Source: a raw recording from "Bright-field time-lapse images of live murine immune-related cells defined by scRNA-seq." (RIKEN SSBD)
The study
The depositors filmed single live mouse cells, isolated them with an automated cell picker and profiled them by single-cell RNA sequencing, which gave each cell its type. One set covers three cell lines (T cell, leukemia, hematopoietic progenitor); the other covers primary blood CD4+ T, CD8+ T and B cells.

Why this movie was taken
It is one of many recordings pairing a cell's appearance over time with its sequencing-based type. This cell was assigned to the leukemia line; the lines were imaged as a mixture (inferred from the file name). Greyscale transmitted light, Nikon Ti2-E inverted microscope, 20x objective, one focal plane, no fluorescent marker; brightness is optical contrast and depends on focus. 30 frames, 1 min apart, 0 to 29 min. The field is a 32 x 32 µm crop, enlarged 4x to 0.08 µm per pixel, with fixed contrast and no frames dropped or averaged. The crop appears re-centred on the cell in each frame (inferred), so travel across the dish cannot be read. No treatment is recorded; medium, temperature and substrate are unknown.

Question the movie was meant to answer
None specific is stated; what do this cell's shape, outline and internal texture look like over 29 min, and do they change?

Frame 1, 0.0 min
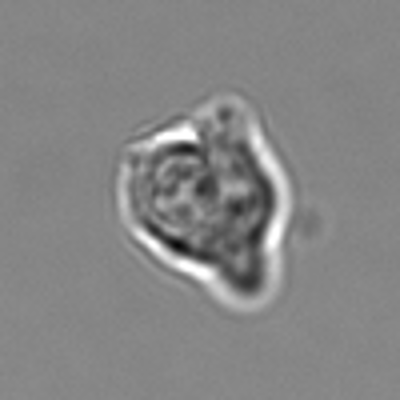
This is a single mouse leukemia-line cell, a blood-lineage cancer cell whose type was assigned afterwards from its own transcriptome. Its shape is set mainly by the actin cortex beneath the membrane. In leukocytes generally, myosin tension rounds the cell up, while local actin polymerisation pushes out thin lamellae, and pressure can inflate blebs where the cortex is weak or detached. The nucleus is the largest and stiffest body inside. With no label, contrast comes from refractive index and focus, so organelles can only be inferred. The series tests how stable this cell's outline and interior are over half an hour.

At the start the cell is not at rest as a sphere: it is angular, roughly 12 by 16 µm, and extends in several directions. One end carries a broad, pale lobe holding a small dark granule, probably a thin protrusion; the opposite end forms a dense, blunt knob, and a third corner is drawn out to a point. This suggests an active cortex, perhaps with some adhesion, although one frame cannot tell extension from retraction. A rounded, ring-edged compartment with mottled contents, set to one side, is probably the nucleus, or part of it. The smooth, continuous outline gives no sign of fragmentation.

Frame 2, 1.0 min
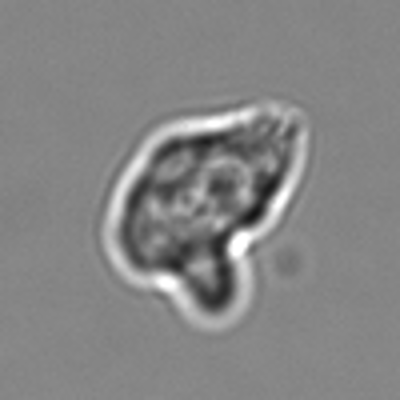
The cell has remodelled its cortex within a minute, so its angular outline is active shape change, not a fixed deformation. The broad pale lobe has given way to a tapered end pointing in a new direction, with fine streaks at its tip that are probably actin-rich ruffles or folds. The pointed side corner has been absorbed into a smooth, rounded flank. The blunt knob persists, now set off by a sharper neck, which suggests local actomyosin constriction or continued attachment there.

A ruffled end opposite a constricted knob resembles the front and uropod of a migrating leukocyte. A faint particle nearby shifts relative to the cell as though the cell had moved about 3 µm toward the ruffled end, but the particle may itself be drifting.

The large ring-edged compartment is no longer recognisable; a smaller ring, about 4 µm wide, lies nearer the ruffled end. The earlier nuclear identification is therefore uncertain: rotation, nuclear deformation or a different focal slice could each explain this.

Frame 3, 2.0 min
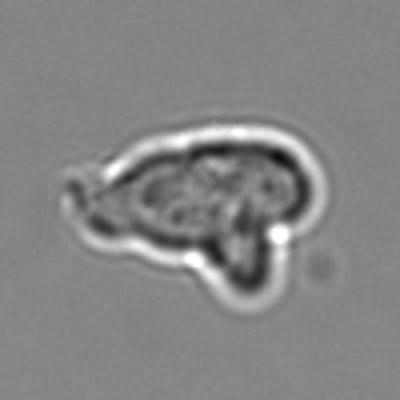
The cell has switched the side on which it protrudes. The ruffled tip has collapsed into a smooth, rounded end, while the formerly rounded flank on the far side of the body has pushed out about 6 µm into a thin, curled, pale-edged tip, probably an actin-rich lamella. The cell is now about 20 µm long. Extension on one side paired with retraction on the other suggests that actin assembly has shifted to a new site while contraction pulls in the old one, although the body swinging around the knob could contribute.

The knob and its two neck notches persist, but the knob has slid nearly 2 µm relative to the nearby particle, while the body has shifted about 2.5 µm toward the new protrusion. If the particle is stationary, the knob is being dragged along and is not firmly anchored. It now sits to the side of the long axis, which weakens the earlier uropod reading and argues against sustained migration in the earlier direction.

The 4 µm ring is gone and the mottled contents are drawn out along the new axis, so the nucleus remains unidentified.

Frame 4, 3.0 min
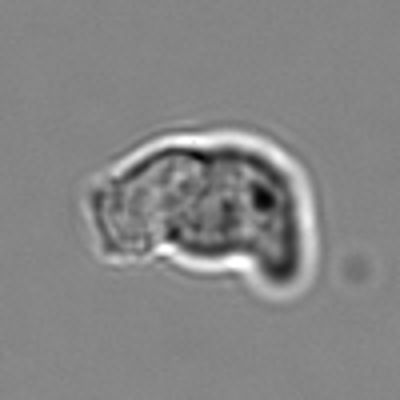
The cell has consolidated its new protrusion into a front and drawn in the opposite side, so it now looks polarised. The narrow, curled tip has fanned out into a thin, ruffled sheet about 6 µm wide, probably a lamella built by branched actin. A sharp notch marks where the sheet meets the thicker body.

Judged against the nearby particle, the rounded far end has pulled in about 3-4 µm while the front has gained only about 1 µm, so retraction dominates. The notch between that end and the knob has smoothed out, leaving the knob as a blunt, trailing tail.

The knob is still about 6 µm from the particle but has slid about 1 µm sideways, while the body as a whole has shifted nearly 3 µm toward the new front. If the particle is stationary, the cell is travelling front-first with the knob lagging behind, although a drifting particle would give the same picture. A uropod-like role is plausible again, now for the new direction.

A dark body about 1.5 µm across now stands out near the rear, possibly a granule or vesicle that has come into focus. The nucleus remains unidentified.

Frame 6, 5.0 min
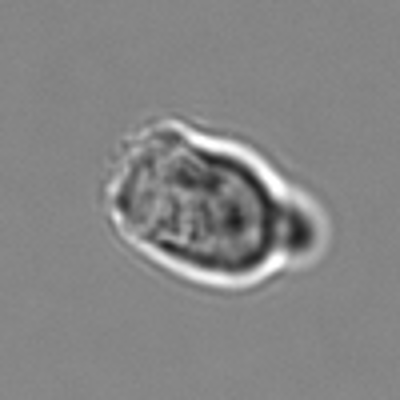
The cell now has a clear front-to-rear axis: a broad, ruffled front opposite a pinched-off tail. By 4 min the sharp notch behind the front had filled in and the body was streamlined. The knob, which had hung sideways, flattened into a rear corner, so it is not a rigid appendage.

By 5 min the main body had shortened and rounded, while the front had broadened into a ragged edge with fine projections, probably actin-rich ruffles. The knob stands out again, now in line with the front, behind a narrow neck. This supports the uropod-like reading: in migrating leukocytes, myosin contraction at the rear squeezes the body forward and leaves such a tail. A bleb re-forming at the same corner is also possible.

The reference particle has left view, which fits continued movement away from it but also drift or defocus, so neither the body's shift nor the tail's slip can be followed further. The dark rear body is blurred by 5 min, and the nucleus remains unidentified.

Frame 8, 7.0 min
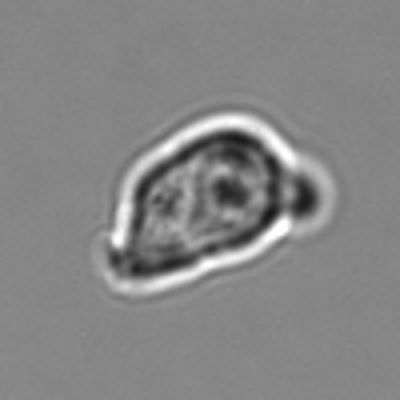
The cell keeps its tail while rebuilding its front. By 6 min the broad ruffled edge had shrunk to a narrow, pale protrusion with small dark lobes at its tip, and the body behind it had rounded into a dome. By 7 min that protrusion had merged into a smooth, tapered corner, turning the front-to-tail axis by roughly 35-40°. Actin assembly probably shifted along the leading side while the rest of the ruffle was withdrawn; rotation of the whole cell could add to the turn.

The knob stays about 3-4 µm wide behind its neck throughout. Blebs in other cells shrink back over about 1-2 min (PMC4632591), so a knob that lasts at least 2 min leans toward a uropod-like tail held by rear contraction, without excluding a slow or repeatedly refilled bleb.

A dark patch near the rear, now about 2.5 µm wide and ringed by paler material, could be a nucleolus inside the nucleus. It may equally be the earlier granule seen at another focus, so the nucleus remains unconfirmed.

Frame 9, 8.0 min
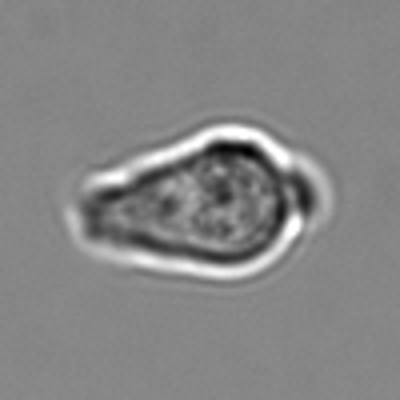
The cell has extended its front and drawn into a teardrop, so the polarity is holding while the leading end is rebuilt. The tapered corner has been replaced by a narrow, blunt protrusion, bringing the cell from about 19 to 21 µm long and swinging its axis back by roughly 15°. The flank beside the old corner has straightened into the new front, which suggests that actin assembly shifted along the leading side while cortical tension narrowed the region behind it.

The knob has flattened into a crescent-shaped cap pressed against the rounded rear, and one of its neck notches has nearly closed. The body may be spreading back into the tail as rear constriction relaxes, or the knob may have tilted partly behind it.

The dark patch now appears as a smaller, fainter spot, about 1.5 µm wide, among several others in a rounded rear region some 7 µm across. It lies the same distance from the tail as before, about 6 µm, so it is probably the same body slightly out of focus. The rounded region with its spots could be a nucleus with nucleoli or a group of vesicles; this view does not separate them.

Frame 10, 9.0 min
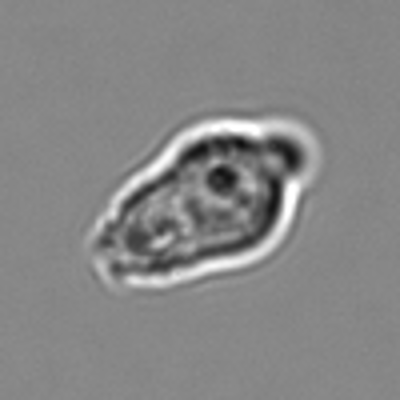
The cell keeps its front-to-tail polarity but broadens the front and lets the tail merge back toward the body. The narrow protrusion has become a wider, blunt lobe with a notched, finely beaded edge, probably fresh actin-rich ruffles. Total length falls only slightly, to about 20 µm. Front and knob have swung together by roughly 20-25°, undoing the previous minute's swing, so a rocking of the whole cell explains this turn at least as well as a shift in actin assembly.

The knob now bulges from a rear corner, with one neck notch almost erased and a wider connection to the body. This favours relaxing rear constriction, although a changed viewing angle could also hide the neck.

A sharp, round, dark body about 2-2.5 µm wide stands out in the rear, 5-6 µm from the tail, matching the 7 min patch in size and place. Defocus probably made it look smaller at 8 min. A nucleolus and a dense vesicle both remain possible.

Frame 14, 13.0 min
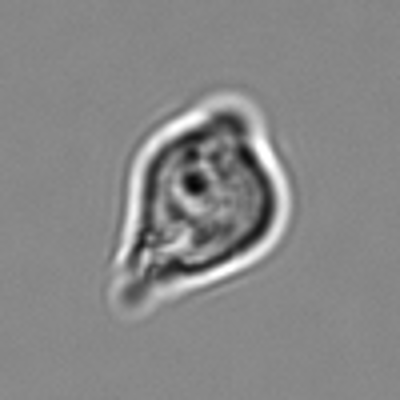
The cell tears down and rebuilds its front within four minutes while its front-to-rear axis turns by roughly 35°, tail and front staying opposed for most of the turn. At 10 min a blurred protrusion, probably a ruffle lifted out of the focal plane, projects beside a rounded lobe. By 11 min two thin extensions, one pointed and one sheet-like, splay apart around a concave edge, suggesting competing sites of actin assembly. By 12 min a single broad front replaces them, with a ragged flank and a thin, smooth-edged lobe marked off from the thick body by a sharp notch. By 13 min it has narrowed to a tapered tip ending in a defocused bulb, while the body has rounded to about 12 µm wide. The front thus settles on the side to which the axis turned, although whole-cell rotation could contribute.

The knob vanishes at 10 min, returns at 11, is sharply necked at 12 and sinks to a shallow cap at 13. This argues against a steadily held tail: rear constriction probably tightens and relaxes, though recurrent blebbing or rotation could contribute.

The dark rear body blurs, then returns compact about 6 µm from the tail, so it probably persists through focus changes; its identity remains open.

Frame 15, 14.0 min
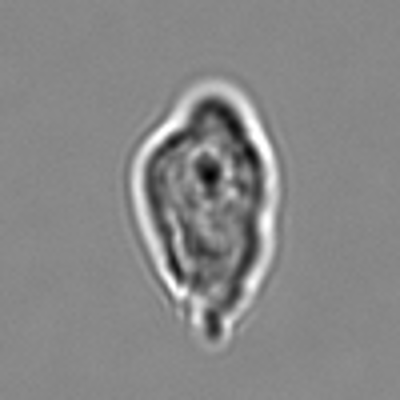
The cell has squeezed itself into a longer, slimmer shape while keeping its front-to-rear polarity. It lengthens from about 18 to 20 µm as the body narrows from about 12 to 10 µm, which fits cortical contraction along the flanks displacing cytoplasm toward both ends, although a roll about the long axis could also narrow it. Both ends swing together by about 25°, with the dark rear body still lying near the axis, so whole-cell rotation probably explains the turn better than a new front site.

The defocused bulb at the leading tip gives way to a short, sharp peg beside a pale lip, probably a small remodelled ruffle or fold. The tail cap swells into a rounded dome about 5 µm wide with one clear notch, consistent with renewed, uneven rear constriction or pressure refilling a bleb.

The dark body changes from round to wedge-shaped with a faint extension. It may be deforming or overlapping the smaller spot beside it at 13 min, so its identity stays open.

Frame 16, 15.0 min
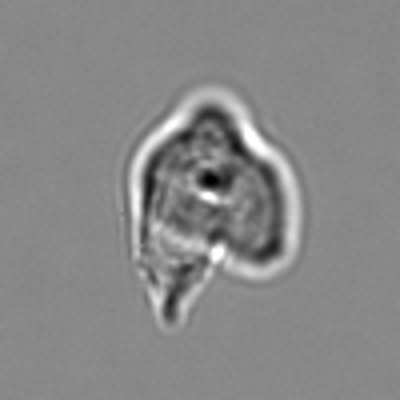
The cell splits its front into two unlike parts within a minute. On one flank a smooth, thick lobe about 6 µm wide bulges out. Beside it, a thinner, ragged-edged sheet tapers to a narrow tip that has shifted about 3 µm sideways from the old peg. A sharp cleft separates them where the tapered front was continuous before. The lobe's smooth rim suggests cytoplasm pushed out by pressure, while the sheet is probably actin-rich. The cleft could be a band of local contraction or a patch of front pulled back. A roll about the long axis could also expose a lobe previously hidden.

The rear holds its position. The tail knob now has notches on both sides, consistent with tightening rear constriction, and the dark body stays 5-6 µm from its tip, so the change is mostly at the front. The cell shortens to 18-19 µm and the lobe widens it to about 13, reversing the slimming. Its projected area hardly changes, as expected if cytoplasm was moved into the lobe from elsewhere in the cell.

The dark body now has a fainter shoulder to one side, which favours two adjoining bodies over one deforming body.

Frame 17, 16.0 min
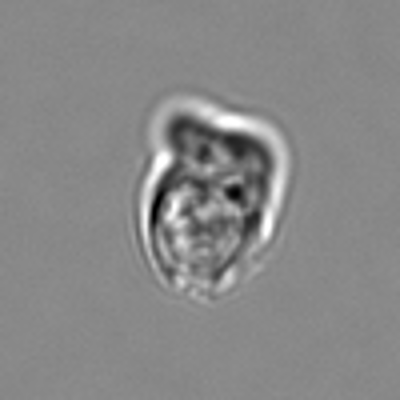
The cell pulls its split front in and compacts within a minute, so the lobe and sheet were short-lived rather than two lasting fronts. It shortens from 18-19 to about 15 µm and narrows by 2-3 µm, and its projected area falls by nearly a fifth. Loss in both directions suggests that the cell has become taller, probably as cortical tension drew lobe and tip back into the body, although tilting could contribute.

The smooth lobe and deep cleft are gone, and the tapered tip has been withdrawn. In their place is a thin, finely frayed edge about 5 µm wide, with a faint veil along the former lobe's flank, both probably ruffling actin, so the front stays at the same end.

The knob now leans from a rear corner, with a sharp notch on one side and a shallow slope on the other. It has swung farther than the body's long axis, so the tail probably bent as well as rotated.

The interior toward the front has turned coarsely mottled, by cytoplasmic rearrangement or a new focal slice. The dark body is compact, about 1.5 µm wide, and its shoulder is much reduced, which weakens the two-body reading.

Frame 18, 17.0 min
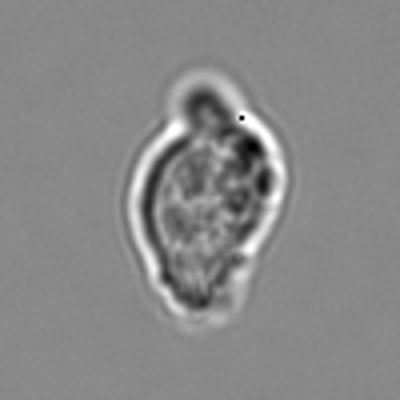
The cell re-extends at both ends within a minute, so the compaction at 16 min was brief, and a tidy front-to-tail axis returns. It lengthens from about 15 to 19 µm while its width rises slightly, to about 12 µm. Its projected area grows by about a quarter, so squeezing in the imaged plane alone cannot explain the change; the cell probably flattened or tilted into the focal plane.

The leaning tail has become an upright knob about 4 µm wide, notched on both sides, consistent with renewed rear constriction, though a roll could also expose its second side. The frayed front has given way to a firmer, tapered end with a pale veil along one flank, probably a remaining ruffle.

The compact dark body is no longer distinct. Several dark bodies now line one flank beside a paler, finely mottled oval region, perhaps an off-centre nucleus with granules or vesicles crowded beside it. A roll or focus change probably exposed this arrangement. The tiny black dot in the bright rim is probably pixel saturation, not a granule.

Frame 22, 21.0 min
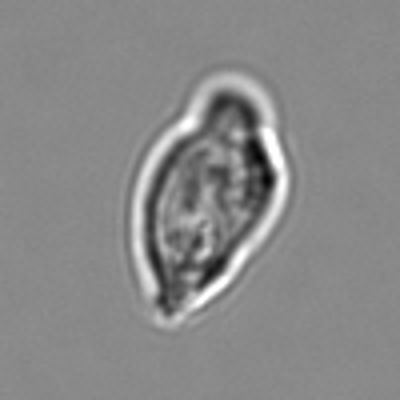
The cell keeps its front-to-rear axis while both ends dissolve and re-form. By 18 min the front has drawn into a tapered tip and the tail knob has sunk to a shallow cap. By 19 min a very thin, pale sheet, probably an actin-rich lamella, reaches about 6 µm ahead of a squared-off body. A minute later only a ragged fringe remains, and by 21 min a narrow tip, so the sheet was probably withdrawn without the thick cytoplasm filling it.

At 19 min a knob about 2 µm wide pops out of the rear flank, then broadens into a shoulder and a blunt corner. That brief life fits a pressure-driven bleb, though an edge-on fold is possible. The tail returns only at 21 min, about 5 µm wide, consistent with renewed rear constriction or a large bleb.

Dark material stays along the same flank, though blurred at 20 min, so the off-centre crowding seen at 17 min was probably not just a passing focal view. The nucleus remains unconfirmed.

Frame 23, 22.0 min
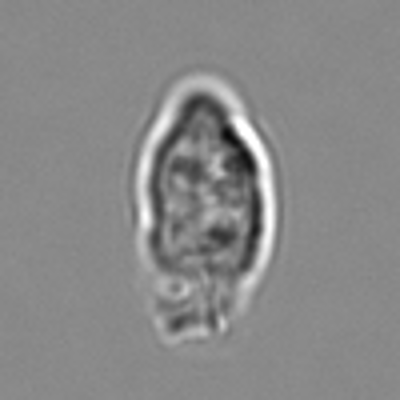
The cell has pushed out a new thin front within a minute: its narrow tip has become a square-ended sheet about 6 µm wide that reaches some 5 µm beyond the body. The thick cytoplasm stops at a sharp transverse edge, leaving the sheet pale and finely folded, as expected of an actin-rich lamella. It resembles the sheet at 19 min, so the front probably advances in repeated bursts. A ring about 2 µm wide with a dark centre lies inside it, perhaps a vesicle trapped there or a ruffle folding over.

The tail has lost both deep notches and tapers smoothly from the body, while the rear flank's corner has flattened. Rear constriction probably relaxed or the bulge was drawn in, although the axis has swung about 15° and a roll could hide the notches.

Dark patches now lie on both sides and near the front, so the one-flank crowding described at 21 min was less lasting than I suggested. The nucleus remains unidentified.

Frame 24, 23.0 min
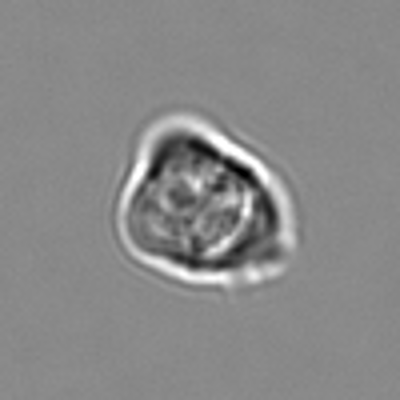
The cell has collapsed its new front and rounded up within a minute, shortening from about 20 to 15 µm while widening from about 10-11 to 12. Its projected area falls by a fifth, the same kind of compaction as at 16 min, so it has probably become taller. The square-ended sheet and the ring inside it are gone. Only a small, beaded corner remains at the leading end, probably ruffle remnants, so this sheet was as short-lived as the one at 19 min. Cortical tension probably pulled cytoplasm back into the body, and one flank now bulges beside a shallow dent below the broad tail dome. The front-to-tail axis has swung by about 40°, so rotation or tilting may account for part of the shortening.

A sharp, curved edge about 6 µm long now bounds a rounded, mottled region on the side facing the front. It is the best candidate yet for a nuclear margin, with thinner cytoplasm beyond it, and a 2 µm dark patch inside could be a nucleolus. However, the withdrawn sheet folding over the body could leave a similar arc, so persistence is needed to decide.

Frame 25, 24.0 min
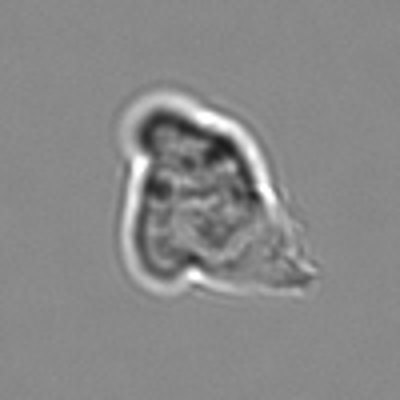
The cell rebuilds its front within a minute of collapsing it, at the same end where the beaded remnant lay, so leading-edge identity probably outlasted the sheet itself. A thin, almost featureless triangular sheet now reaches about 6 µm beyond the thick body, with fine folds at its tip, and total length rises from about 15 to 18 µm. This is the third such sheet since 19 min, which strengthens the reading of repeated actin-driven bursts.

The flank that bulged at 23 min has become a smooth lobe about 4-5 µm wide, cut off from the sheet by a sharp cleft. It resembles the split front at 15 min, probably pressure-pushed cytoplasm beside a contracted or anchored spot. The tail dome again overhangs a deep notch on one side, consistent with renewed rear constriction.

A fainter curved band still bounds the mottled interior at the sheet's base. Its survival after re-extension weakens the folded-sheet explanation, but it could mark the edge of thick cytoplasm rather than a nucleus, and the possible nucleolus is no longer recognisable.

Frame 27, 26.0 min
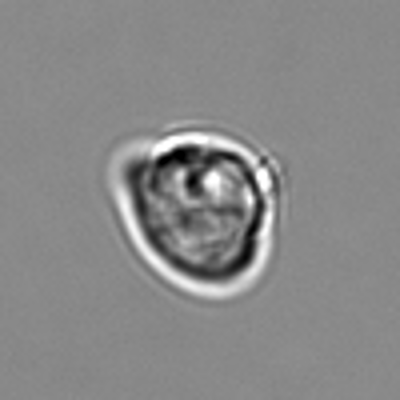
The cell pulls in both ends and rounds up, losing its clear front-to-tail shape for now. At 25 min it is still polarised: the smooth lobe and cleft have been absorbed, as after 15 min, and the triangular sheet has crumpled into a ragged, defocused ruffle. The tail is drawn out into a finger about 4 µm wide, consistent with rear contraction. A minute later the ruffle has shrunk to a small beaded spot on one shoulder and the tail is only a blurred shoulder. The cell shortens from about 18 to 14 µm, the third such compaction after those at 16 and 23 min.

Its projected area has dropped by more than a fifth in two minutes and its dark rim is thicker, which suggests a taller, rounder cell, probably through cortical tension as front actin disassembles, though tilting could contribute.

The curved band at the sheet's base has not persisted, so the nuclear-margin reading at 23 min is weakened. A compact dark body about 1.5 µm wide is again distinct near the tail, now beside a bright spot; these could be neighbouring vesicles or focus effects of one dense body.

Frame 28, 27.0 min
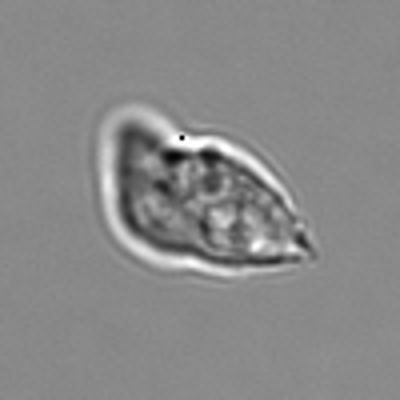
The cell breaks out of its rounded state within a minute and becomes elongated again, so the compaction at 26 min was a brief pause, not lasting rounding. It stretches from about 14 to 18-19 µm and slims from about 12 to 10-11 µm. Its projected area rises by about 15%, so squeezing along the flanks is not the whole explanation: the cell has probably also flattened or tilted back into the focal plane, with actin assembly helping at the tip.

The blurred tail-side shoulder has swollen into a broad, smooth lobe, separated from the body by a notch on one flank and a shallow dent on the other. Cytoplasm has probably been pushed into it, and its soft focus suggests that it lies at another height. The opposite end tapers to a sharp, frayed tip, perhaps a small ruffle. The broad lobe could instead be a new front with the point trailing, so polarity may have reversed.

The dark body and its bright neighbour have given way to a pale-ringed spot and a smaller separate one, so neither pairing nor identity is settled.

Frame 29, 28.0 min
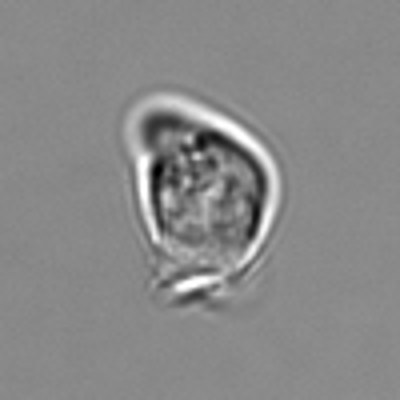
The cell has re-established a recognisable front and tail within a minute. The sharp, frayed tip has broadened into an edge about 5-6 µm wide, where the thick rim gives way to a thin, pale zone ending in a folded band. This is probably an actin-rich ruffle lifting or folding back. At the opposite end, the broad, blurred lobe has shrunk to a cap about 4 µm wide with a notch on one side, so its cytoplasm has probably moved back into the body under rear contraction. This pairing weakens the polarity reversal I raised at 27 min: the lobe was more likely a swollen tail.

The cell shortens from about 18-19 to 16-17 µm at a nearly unchanged width of 10-11 µm, so the loss is at the ends, while both ends swing together by about 45°, so whole-cell rotation or a roll probably contributes.

Small dark and bright bodies now cluster near the tail, perhaps granules or vesicles, with finer mottling toward the front. The pale-ringed spot is not recognisable, and no nuclear margin is clear.

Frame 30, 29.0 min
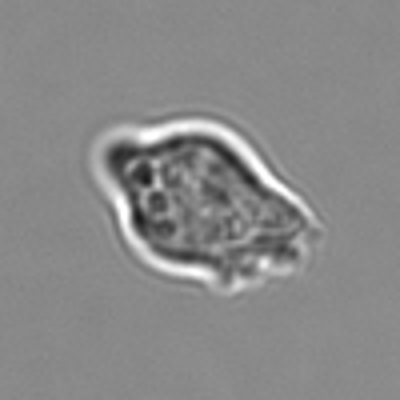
The cell keeps its front and tail through the last minute while re-extending, lengthening from about 16-17 to 18-19 µm and widening by about 1 µm. Its projected area rises by about 15%, so it has probably spread or tilted into the focal plane. The narrow folded band at the front has opened into a ragged, beaded edge about 9 µm wide, ending in a thin point. A bright crease separates it from the mottled body, probably marking overlapping actin-rich ruffles. The tail is drawn into a blunt cap with concave flanks, consistent with rear contraction. Both ends swing back together by about 45°, returning the axis to where it stood at 27 min, so the cell rocked to and fro rather than turning steadily.

The cluster near the tail now resolves into three round, pale-rimmed dark bodies, each about 1.5 µm wide. Their position just inside the rear cortex favours vesicles or granules over nucleoli, though focus may have revealed them. The nucleus remains unconfirmed.

Over 29 min the cell never settles: its fronts last only minutes and its tail repeatedly tightens and relaxes, yet its outline shows no fragmentation. Whether it travelled cannot be read once the early reference particle has gone.

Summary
This mouse leukemia-line cell looked like a motile leukocyte: it stayed polarised for most of the movie while continually rebuilding both ends. In leukocytes generally, branched actin pushes out thin sheets at the front, while actomyosin tension contracts the rear into a uropod. Neither was labelled here, so those mechanisms are inferred.

The cell began angular (0 min), switched protrusion side at 2 min, and by 5-7 min had a front opposite a necked tail knob. The front then changed almost every minute: splayed extensions at 11 min, a smooth lobe beside a ragged sheet at 15 min, and thin sheets at 19, 22 and 24 min that did not last. The tail knob sank and returned repeatedly, probably as rear constriction relaxed and tightened, although blebbing or rolling could contribute. Three times, at 16, 23 and 26 min, the cell compacted to about 14-15 µm and lost about a fifth of its projected area, each time re-extending within a minute. It ended with a ruffled front and blunt tail (29 min).

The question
The movie answers the shape question clearly: the outline changes every few minutes. Length ranges from about 14 to 20 µm, passing through angular (0 min), knobbed (7 min), spindle-like (14 and 21 min), cleft (15 min) and compact (16, 23 and 26 min) forms. The rim stays smooth over thick parts and ragged over thin fronts, with no fragmentation.

It answers the texture question only partly. The interior remains mottled with dark bodies, but rolling and the single focal plane confound their rearrangement. The curved edge at 23 min was a nuclear candidate that did not persist. Three other leukemia-line cells in the same set also elongated and kept remodelling, to differing degrees, while two T-line cells stayed nearly round. That fits restless shape being typical of the leukemia line, but five comparison cells cannot establish it.

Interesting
1. Short-lived sheets (19, 22 and 24 min) and brief compactions (16, 23 and 26 min) suggest a cortex alternating between actin-driven spreading and contraction, perhaps from an excitable actin network. Crawling neutrophil-like HL-60 leukemia cells also build thin, ephemeral sheets at the front (PMC5614560). Confidence is low to moderate, because there are only three events of each kind at one-minute sampling. Imaging actin and myosin reporters every few seconds, with and without Arp2/3 or myosin inhibition, would test this.

2. The front-to-tail axis held within about 15° from 14 to 22 min although the front was rebuilt repeatedly, so polarity outlasted individual protrusions. The turning came mostly in steps, at 11-14 and 22-23 min, with brief swings that reversed at 7-9 and 27-29 min; the net turn from 7 to 29 min was roughly 115-140°. The cell may steer as a unit, or simply rotate on weak adhesions. In HL-60 cells, removing Arp2/3-dependent protrusions makes turns much rarer (PMC5614560). The net turn is fairly certain, its cause is not. Tracking uncropped positions with an attached surface bead or a uropod marker would separate the two.

3. A compact dark body recurs about 5-6 µm from the tail between 7 and 16 min, and three pale-rimmed ones sit near the tail at 29 min. Another leukemia-line cell in the set carries a similar dark body at the base of its tail for much of its recording. Lysosomes gather at the uropod of migrating dendritic cells (PMC8184920), so vesicles or granules held at the rear are plausible. Confidence is low, because focus changes could reveal or hide them. DNA, lysosome and lipid dyes in a z-stack would identify them.

